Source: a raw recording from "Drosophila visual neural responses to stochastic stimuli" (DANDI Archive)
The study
The authors image neurons of the motion-detection circuit in the optic lobe of living fruit flies by two-photon microscopy during visual stimulation. They alter ion channel expression in single cell types to ask how the timing of excitatory and inhibitory inputs relates to the speed tuning of the direction-selective T4 and T5 cells.

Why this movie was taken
It is one of many recordings collected to measure visual responses of circuit neurons with altered channel expression. This female fly carries RNAi against the potassium channel slowpoke in Mi1, an excitatory medulla input to T4. Mi1 neurons express GCaMP6f (brighter when calcium rises; 930 nm excitation). One fluorescence panel, fixed contrast. The excerpt covers raw frames 4345-5124 of 11577, 4 averaged per frame: 195 frames, about 0.31 s apart, 0 to 59.69 s, assuming the stated 13 Hz (a series header says 3 Hz, taken to be an error). What was shown during the clip is not stored; stripes or uniform flicker are probably stray stimulus light. Frames appear already motion-corrected, so black margins or jumps can occur; 1 px smoothing; no bleaching correction. Scale not recorded; orientation may be rotated or mirrored. The clip was not chosen for its content and may be uneventful.

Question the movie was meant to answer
Does Mi1 calcium fluorescence change over this minute of the session, and if so where, when and how quickly?

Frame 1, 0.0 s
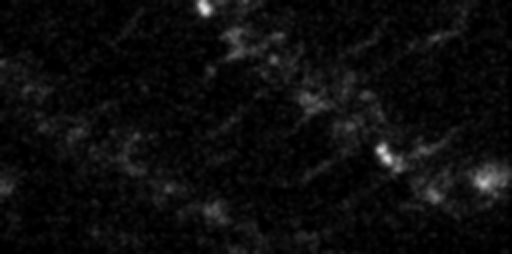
Mi1 neurons repeat about once per column of the fly's medulla, relaying brightness increments toward motion detection. From other work, lamina cell L1 releases glutamate that inhibits Mi1. Light hyperpolarizes L1, relieving that inhibition, so Mi1 depolarizes, calcium enters and its terminals in layers M9-M10 release acetylcholine onto T4 dendrites. The sign inversion does not rest on that synapse alone: GABA receptors share it, and cells downstream of L1 keep responding after a cell-specific loss of the glutamate-gated chloride channel (PMC6845231). Slowpoke, a potassium channel opened by depolarization and calcium, would normally help repolarize the membrane. Knocking it down might therefore prolong or reshape Mi1 responses and shift T4 speed tuning, though one recording without a control cannot show that.

Here Mi1 processes form two patchy bands of arbors running diagonally, crossed by thin oblique neurites that fit axons linking layers in each column. The bands are probably two of the layers where Mi1 branches (M1, M5 and M9-M10), but which ones is not certain. Most arbors are dim, consistent with modest calcium, while a few compact spots along or beside the upper band are much brighter. Those could hold more calcium, carry more GCaMP6f, lie better in focus or be autofluorescent; a single frame cannot separate these. This is mid-session, so it is a starting level rather than proven rest. A calcium response should rise and decay within the arbors, ideally column by column, while structural brightness should stay fixed.

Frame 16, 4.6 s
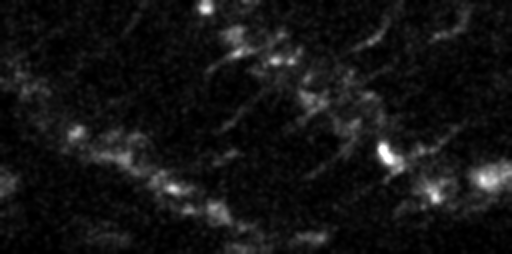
Calcium probably rises in many Mi1 arbors together, in both layers, and in steps rather than as one slow climb. Both bands stay near their starting level until 1.5 s. Between 1.5 and 2.2 s the lower band gains more than half of its brightness and the upper band about a third, with neither clearly first. Both then hover until a second step from 4.3 to 4.6 s, which leaves the lower band a nearly continuous row of bright patches and sharpens several oblique neurites. Because neighbouring columns rise together, a shared drive such as a broad light increment relieving L1 inhibition could explain it, but the stimulus is unknown.

Steps of 0.3-0.6 s suit GCaMP6f, so nothing here requires an unusually slow Mi1 response. The level held between the steps would need sustained or repeated depolarization, which losing slowpoke might favour, though nothing here tests it. The brightest spot dips near 1.5 s and peaks near 4.6 s, and the large diffuse patch beyond the upper band brightens by about half over the same seconds. A broad patch is less sensitive than a thin neurite to small movements in depth, which favours calcium, although some movement cannot be excluded.

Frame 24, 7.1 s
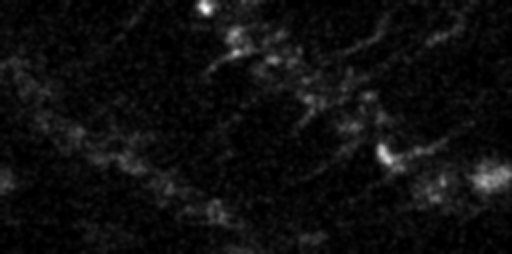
Mi1 calcium probably falls back over these seconds, most clearly in the lower band. Its row of bright arbors is still strong at 4.9 s, fainter by 5.5 s, partly regained around 5.8 s and a dim, diffuse strip by 6.8-7.1 s. The upper band dims less, so the layers differ again, as they did during the rise.

GCaMP6f's own decay usually takes well under a second, so a decline over about two seconds suggests that the drive wanes or that Mi1 clears calcium slowly. Weak repolarization without slowpoke could contribute, but that is a guess.

Several neurites stay sharp at 7.1 s, including the one leaving the brightest spot, which weakens a simple loss of focus. Yet a neurite between the bands fades, and that brightest spot dims abruptly between 6.2 and 6.8 s along with the cluster beside it, while the spot at the top of the upper band barely changes. A small tilt or shift of the imaging plane could therefore still contribute.

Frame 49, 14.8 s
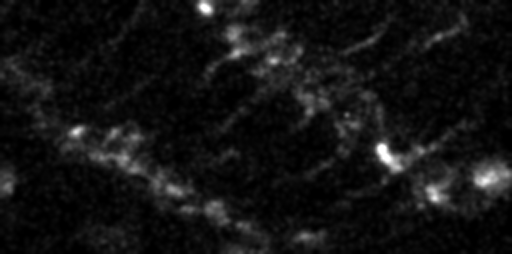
Mi1 calcium probably flickers at a low level for several seconds and then rises again across many columns, in both layers together. Small shared rises at 9.5 and 11.7 s each fade within about a second, the first of them in a single step to the lower band's low at 9.8 s. Both layers are low again at 12.3 s. From 12.3 to 12.6 s the lower band nearly doubles and the upper band gains more than half. After further ups and downs, the lower band at 14.8 s is again a row of distinct bright patches and the upper band is at a similar multiple of its low. A rise within about 0.3 s suits GCaMP6f and argues against any fixed slowness from losing slowpoke. Repeated excitation shared across columns, perhaps changing light relayed through L1, would fit, but the stimulus is unknown.

The compact spots and thin neurites fade and recover with the arbors, including the spot at the top of the upper band that earlier seemed steady. Calcium could spread through whole cells, but tissue movement in depth could also do this. The patch beside the brightest spot stays fairly bright at 12.3 s, when most arbors are dim, so uniform dimming alone cannot explain everything.

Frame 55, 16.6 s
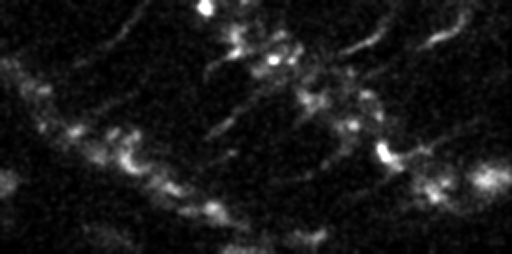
Mi1 fluorescence now swings up and down across columns within about a second, so calcium probably follows a repeated shared drive rather than settling at a plateau. Both bands peak at 15.4 s, sink to a low by 16.0 s and are bright again at 16.6 s. The lower band starts to recover at 16.3 s, while most upper arbors wait for the last step and then brighten within about 0.3 s. The fall removes about half of the lower band's signal in 0.6 s. That is within reach of GCaMP6f, whose signal is expected to decay at roughly 1-5 per second at 20 °C (PMC5138832). If it is all calcium, Mi1 without normal slowpoke can still clear it about that fast.

The two peaks are not copies. At 16.6 s the far end of the lower band has joined in, its brightest spot at 15.4 s is weaker, and different neurite segments stand out. Different columns could be active, but a shifted imaging plane could explain the changed neurites as well. The large patch beyond the upper band dims by only about a seventh at 16.0 s, which argues against purely uniform dimming.

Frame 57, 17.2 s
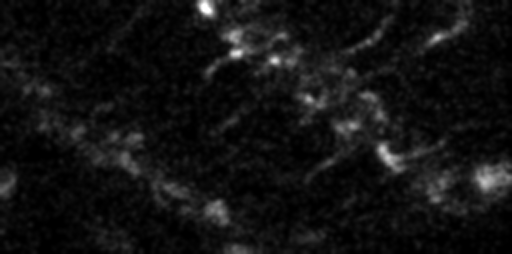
Mi1 calcium probably falls again across columns, the second fall since 15.4 s, which fits a repeated shared drive rather than sustained depolarization. The lower band goes first: it has already weakened at 16.9 s, when the upper arbors reach their peak together with the outer neurites beyond that band. By 17.2 s the lower band has lost nearly half of its signal, while the upper band has lost about a third of its peak and is still well above its earlier low. The lower layer also began the preceding recovery first, so it may lead by roughly one frame in both directions. Differences in calcium entry or clearance between layers could produce that, but two swings are little evidence.

The neurites do not change in step. The thick outer neurite and the curved neurite of the upper cluster brighten at 16.9 s as the lower arbors fade, the neurite between the bands fades gradually, and the one below the upper cluster holds its place and strength. Cells with separate calcium time courses could do this. Movement in depth remains an alternative, so the speed of these swings is not yet a secure clearance rate.

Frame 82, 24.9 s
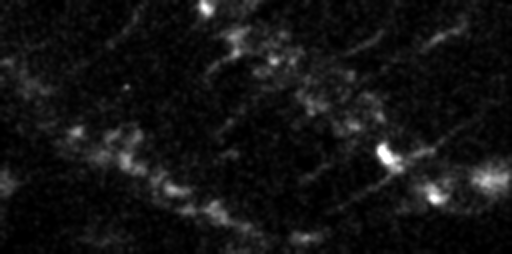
Mi1 calcium probably falls to a low, with the upper layer lingering, and then rises again in both layers. The lower band is already weak at 17.5 s, while the upper arbors and outer neurites stay bright until 17.8 s and are faint by 18.5 s. A brief pulse lifts both layers at 18.8-19.1 s, before a quieter low from 19.7 to 20.9 s. A second pulse at 21.5 s lasts about one frame. The main rise peaks at 22.8 s, when both bands are nearly twice as bright as at 20.9 s or more. They sag together at 23.7-24.3 s and are bright again at 24.9 s, the lower band as a row of distinct patches. Renewed drive shared across columns could explain this, with sub-second swings riding on a slower rise, but the stimulus remains unknown.

The compact spot at the far end of the upper band roughly doubles between 20.9 and 22.8 s and keeps more of its gain than the arbors at 23.7 s, which could mean slower clearance in that cell. The neurites beside and below it brighten with it. The large diffuse patch beyond it also gains about 40% and holds that level to 22.8 s, so it shares the slow rise but not the quick swings, as a larger, slower calcium compartment would.

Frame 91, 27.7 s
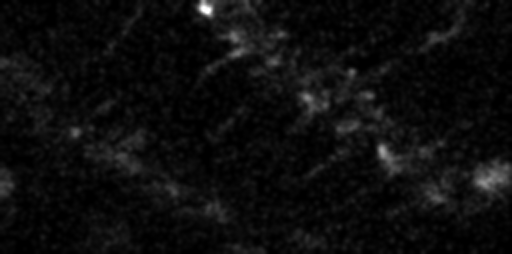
Mi1 calcium probably peaks twice, at 25.2 and 25.8-26.2 s, and then declines in both layers, as if a shared drive outlasts its onset and then wanes. The upper arbors join the lower ones at 25.2 s, both sag by about a quarter at 25.5 s, and both recover, the upper band reaching its strongest at 26.2 s. The lower band weakens from 26.5 s and is a faint strip by 27.7 s. Several upper clusters, the thick outer neurite and the spot at the top of the upper band hold or brighten until 27.4 s. Lower arbors also led the fall near 17 s, so layer differences in calcium entry or clearance remain plausible.

The decline takes about 1.5 s, slower than the swings near 16 s. Fading input could explain that without any effect of losing slowpoke.

The brightest compact spot peaks at 25.8 s and shrinks steadily, but the patch beside it is already faint at 26.5 s. Its neurite stays clear through 26.8 s, which favours calcium over simple defocus. The large patch beyond the upper band loses about a third as well, more smoothly than the arbors. At 27.7 s the upper cluster's curved neurite remains visible while others have faded, so cells may fall at different times, or slight movement in depth may contribute.

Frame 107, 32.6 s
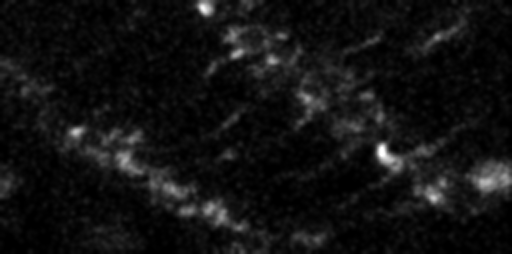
Mi1 calcium probably stays mostly low for about four seconds and then rises abruptly across neighbouring columns, more strongly in the lower layer. The low is broken at 30.5 s by a single-frame pulse in both layers, which nearly doubles the lower band's signal and is largely gone at 30.8 s. The lower band starts to strengthen at 32.0 s, sags slightly, and between 32.3 and 32.6 s jumps by more than half into a row of distinct bright arbors. Upper arbors gain about half in the same step. A rise within about 0.3 s suits GCaMP6f following a shared drive. Strong episodes have now come near 5, 15-17, 25-26 and 33 s, roughly ten seconds apart, which suggests a recurring drive, though the stimulus is unknown.

The thin neurites mostly brighten in the same step: at 32.6 s a short one between the bands sharpens and the curved neurite at the upper cluster's edge regains its earlier strength. The large patch beyond the upper band starts rising earlier, near 31.4 s, and by 32.6 s has gained more than a third. Broad and fine structures therefore rise in the same episode, which fits calcium better than a change of focus alone.

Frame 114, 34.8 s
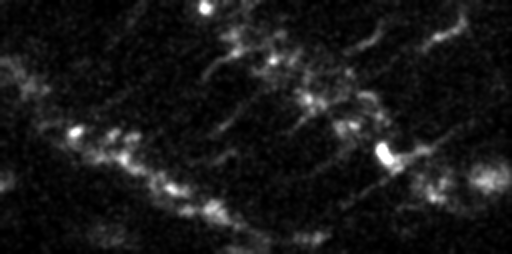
Mi1 calcium probably dips after the 32.6 s peak, recovers fully, sags again and then jumps in both layers together. The lower arbors weaken by 32.9 s, are back at their 32.6 s level at 33.5-33.8 s and fall by about a quarter at 34.2-34.5 s. At 34.8 s they nearly double into a row of bright patches, and the upper clusters brighten in the same step. A rise within about 0.3 s suits GCaMP6f following a brief drive shared across columns, and here neither layer leads. The peak comes about two seconds after the previous one, while the arbors are still raised, so both may belong to one episode that contains quicker swings.

The neurites, including those leaving the brightest spot, and the compact spots brighten too, so calcium may rise throughout the cells. The large patch beyond the upper band has already climbed to a high level and does not brighten in this last step. A slow compartment would do that, but tissue returning to the focal plane, or moving less during averaging, would also favour fine structures over a broad patch. Several neurites keep their paths while dim at 34.5 s, however, so a complete change of plane is unlikely.

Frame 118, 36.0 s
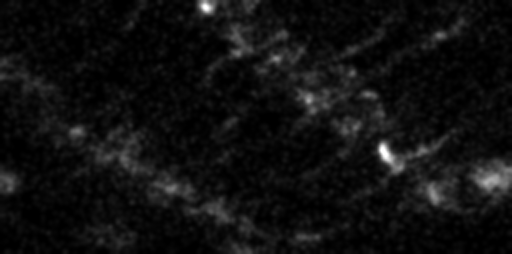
Mi1 calcium probably declines over about a second after the jump at 34.8 s, with the lower layer falling first. Lower arbors dip at 35.1 s, partly recover at 35.4 s and are clearly weaker by 35.7 s. The upper band instead reaches its peak at 35.4 s, and most of its clusters and several neurites remain distinct at 35.7 s. That sharpness favours a real calcium fall in the lower layer at this step over simple defocus. As this layer also led the falls near 17 and 27 s, it may clear calcium faster or lose its drive sooner. The arbor near one end of the lower band fades without the 35.4 s recovery, so columns may differ.

The last step is less secure. By 36.0 s both layers, most neurites and the brightest spot dim together, while the large patch beyond the upper band stays bright. The fainter diffuse patches outside the lower band hold or weaken slightly. Fading input could lower calcium throughout Mi1, with larger compartments responding more slowly, but loss of fine structure with broad patches preserved also fits movement in depth, so this drop should not be read as a clearance rate.

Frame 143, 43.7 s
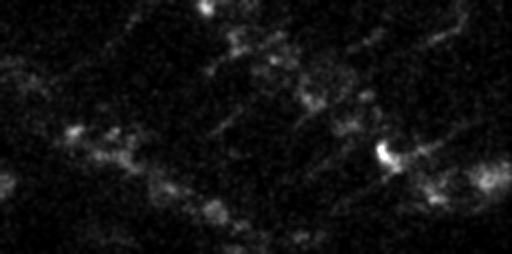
Mi1 calcium probably recovers briefly after 36.0 s, sinks to its lowest level so far, then rises again across columns. Both layers swing at a modest level until 37.5 s, when the upper band reaches a short peak, and both drop at 37.8 s. At 38.2-38.5 s a smaller pulse is selective: one arbor near an end of the lower band, the spot at the top of the upper band and the brightest spot brighten, while most lower arbors stay low. Both layers then fade to a minimum at 40.6-40.9 s. From 40.9 to 41.8 s the lower band's signal more than doubles, and its arbors remain a distinct row at 43.7 s while the upper clusters gain less. A renewed shared drive with stronger calcium entry in the lower layer would fit.

At 37.2 s the brightest spot and its neurite are dim while the central upper cluster and a neurite between the bands stand out. Different cells could be active, though such an exchange also suits a slight shift in depth. The large patch beyond the upper band falls by about a quarter to 39-41 s and recovers with the arbors by 41.8 s, in smaller proportion. A broad structure following the same slow course favours calcium over movement alone.

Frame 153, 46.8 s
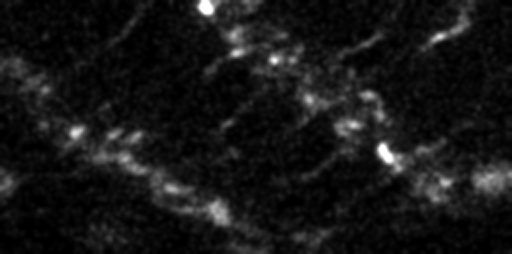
Mi1 calcium probably fluctuates around a raised level, dips, and then jumps in both layers. The arbors weaken at 44.6 s and pulse at 44.9 s, when the lower band is brighter than at 43.7 s. They hold a moderate level through 45.8 s and reach a low at 46.2 s. The lower band makes more than half of its recovery by 46.5 s, when most upper arbors have gained little. By 46.8 s it is a continuous bright row and the upper clusters brighten strongly with it. A rise within about 0.6 s fits a drive shared across columns and resembles the jump at 34.8 s. Because the upper layer joins fully, the stronger calcium entry I suggested for the lower layer cannot be a fixed property.

The spot at the top of the upper band and several neurites beyond that band also brighten, most of all in the last step. The neurite below the brightest spot behaves differently: it is somewhat brighter at 46.5 s and has weakened at 46.8 s, while the large patch beyond the upper band gains only slightly. Different cells could peak at different moments, or a slight shift in depth could contribute. A single frame of a faint neurite is weak evidence for either.

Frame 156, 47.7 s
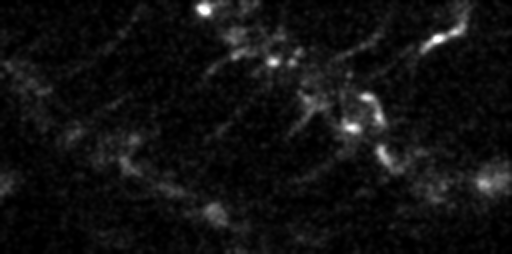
Mi1 calcium probably falls in the lower layer straight after the 46.8 s jump, while much of the upper layer holds. The lower band's continuous row is already much weaker at 47.1 s; a few arbors hold at 47.4 s, and by 47.7 s only dim patches remain. This again puts the lower layer first in a decline, consistent with faster clearance or an earlier loss of drive there. The band loses nearly 40% of its signal in about 0.3 s, which is quick but within the range of GCaMP6f's own decay, roughly 1-5 per second at 20 °C (PMC5138832). The fall is therefore too fast for a marked, general slowing of Mi1 calcium clearance, if it is all calcium.

Neighbouring upper structures move in opposite directions. The brightest spot dims steadily and the neurite beside it fades, while the curved neurite, the compact spot next to it and the thick neurite outside the band brighten together to a peak at 47.4 s. These three also rose together near 17 s and may belong to one Mi1 cell whose calcium outlasts that of its neighbours. The tissue also moves slightly within the plane by 47.7 s, so some movement in depth may contribute.

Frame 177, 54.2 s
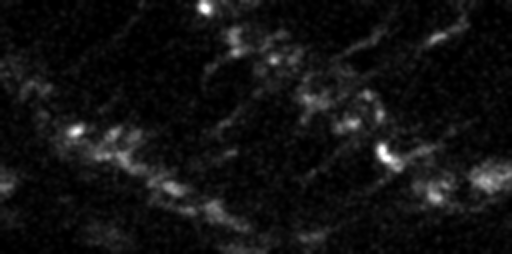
Mi1 calcium probably stays low for about three seconds and then climbs through a series of brief swings. The lower band is faint from 48.0 to 51.1 s, apart from one arbor near an end that stands out at 49.2-49.8 s. Both layers pulse at 51.7 s, when the lower band nearly doubles, and again at 52.3 and 53.2 s, with dips between them. At 54.2 s the lower band is a row of distinct arbors with a strong spot toward one end, and the upper clusters are similarly raised. The last rise, from 53.5 s, takes about 0.6 s. Renewed drive shared across columns would fit, with sub-second swings on a slower climb.

The thick outer neurite and the curved neurite and compact spot of the upper cluster fade more slowly than the lower arbors, and the thick one is still clearly raised at 50.2 s. Slower calcium clearance or longer drive in that cell could do this. The brightest spot and the neurite leaving it stay low until 51.1 s and then strengthen, with a sharp peak at 52.3 s. The large patch beyond the upper band is near its low until 50.2 s and gains about 40% by 54.2 s, so it shares the slow climb.

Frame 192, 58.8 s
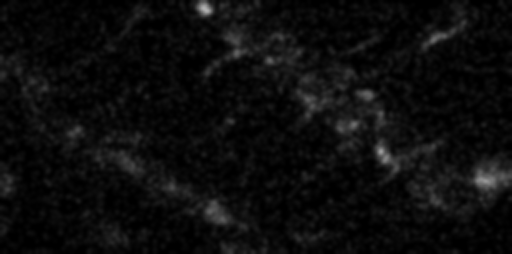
Mi1 calcium probably peaks across both layers at 54.8 s, then falls over about four seconds through several quick swings, as though a shared drive wanes. The upper clusters strengthen in the first 0.6 s, when the lower arbors are already bright. At 55.1 s both bands lose more than a third of their signal in one step, and both rebound by 55.7 s. The lower band regains much of its brightness again at 56.3 s and still holds at 56.6 s. It then collapses to a faint strip by 57.2 s while several upper clusters persist, so it again leads the steepest fall. Its slight recovery at 57.8-58.2 s does not last, and both layers are low at 58.8 s.

The brightest spot swings with the arbors and falls with them after 56.6 s, so it gives no sign of slower clearance, although its display saturates at the peaks. The thick outer neurite and the upper cluster's curved neurite do persist, staying strong until 58.2 s and distinct at 58.8 s, which favours cell-specific calcium over complete defocus. The neurite below the brightest spot sharpens at 55.7 s as both bands rebound. Across the minute, Mi1 fluorescence rises and falls repeatedly, but neither a light response nor a slowpoke effect is established.

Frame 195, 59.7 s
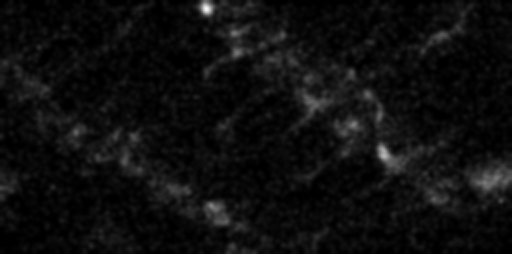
Mi1 calcium probably stays near its low through the end of the clip, with at most a modest regain. The arbors of both layers are faint at 59.1 s. Several lower-band patches strengthen slightly at 59.4 s, but they do not grow into the continuous row of earlier peaks and are little different at 59.7 s, when the upper band edges up as well. This could be a small fluctuation in shared drive or the start of another rise that the clip cuts off.

Other small changes are hard to assign. The neurite between the bands, below the upper clusters, emerges and becomes distinct by 59.7 s, while the thick outer neurite dims and only partly returns. The compact structure at the far end of the upper band lengthens at 59.1-59.4 s and then shortens. The tissue shifts very slightly within the plane in the last step, so movement in depth may contribute, but single dim frames are noisy and separate cells may also differ in calcium. Even the small regain in the lower layer is therefore uncertain.

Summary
Mi1 neurons occur about once per medulla column and carry brightness increments to T4. From other work, light hyperpolarizes L1, relieving its glutamatergic inhibition of Mi1, with GABA receptors sharing the sign inversion (PMC6845231); Mi1 then depolarizes, calcium enters and its terminals release acetylcholine. Slowpoke would normally help repolarize the membrane.

Here two bands of Mi1 arbors brighten and fade together across neighbouring columns. If the broad patches outside the lower band are cell bodies, that band is probably M1 and the upper one M5. The arbors follow a slow rhythm of about 9.8 s: bright near 5, 15-17, 25-26, 33-35, 42-47 and 54-56 s, low near 0, 10, 18-21, 28-30, 39-41, 48-51 and 57-60 s. On it ride swings that can remove about half the signal within 0.6 s. The upper band swings less in proportion but joins fully at 16.6-16.9, 34.8, 46.8 and 54.8 s. Arbors end near their starting level. Probably most of the change is calcium following a recurring shared drive, with slight tissue movement adding to it.

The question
Largely yes. Mi1 fluorescence clearly changes, in both layers, compact spots, neurites and broad patches. The lower band's signal above background varies more than fourfold, from the low at 40.9 s to the peak at 34.8 s. Its quickest large rises take about 0.3 s (34.5 to 34.8 s); its falls take from about 0.3 s (nearly 40% from 46.8 to 47.1 s) to about four seconds with rebounds (54.8 to 58.8 s). Bright and dim periods show nearly the same structures at the same width and place, and the large patch beyond the upper band follows the slow rhythm, about twofold at its extremes, while dark tissue stays flat. This favours calcium over focus or gain changes but does not exclude small movements in depth. Without stimulus times or a control for the knockdown, neither light responses nor a slowpoke effect can be judged.

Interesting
First, the drive recurs about every ten seconds. A similar period of about 10 s appears in the same kind of recording from a second slowpoke-knockdown fly and from a fly overexpressing slowpoke, while a third knockdown fly stayed nearly flat. The rhythm is therefore probably set by the session, perhaps by the stimulus, rather than by losing slowpoke. I am sure of the recurrence, less so of its cause. Stimulus logs, a dark period and recorded body movement would separate the possibilities.

Second, the lower layer falls back before the upper (near 17, 27, 35, 47 and 57 s). Across the whole minute, and in both halves of it, the lower band's level predicts the upper band's next frame better than the reverse. Its calcium might clear faster, or its input might end sooner. Confidence is moderate. Fast volumetric imaging with a calcium-insensitive red marker, in knockdown and control flies, would test it.

Third, neighbouring structures form separate groups. The thick outer neurite, the curved neurite and the compact spot beside it share almost one time course, outlasting the lower arbors after 17, 47 and 57 s; the brightest spot and its neurites share another. They may be individual Mi1 cells with different drive or clearance, and the large patch a slower compartment such as a cell body. Confidence is moderate for the groups and low for identity, because the brightest spot saturates. Single-cell labelling and unsaturated data would help.

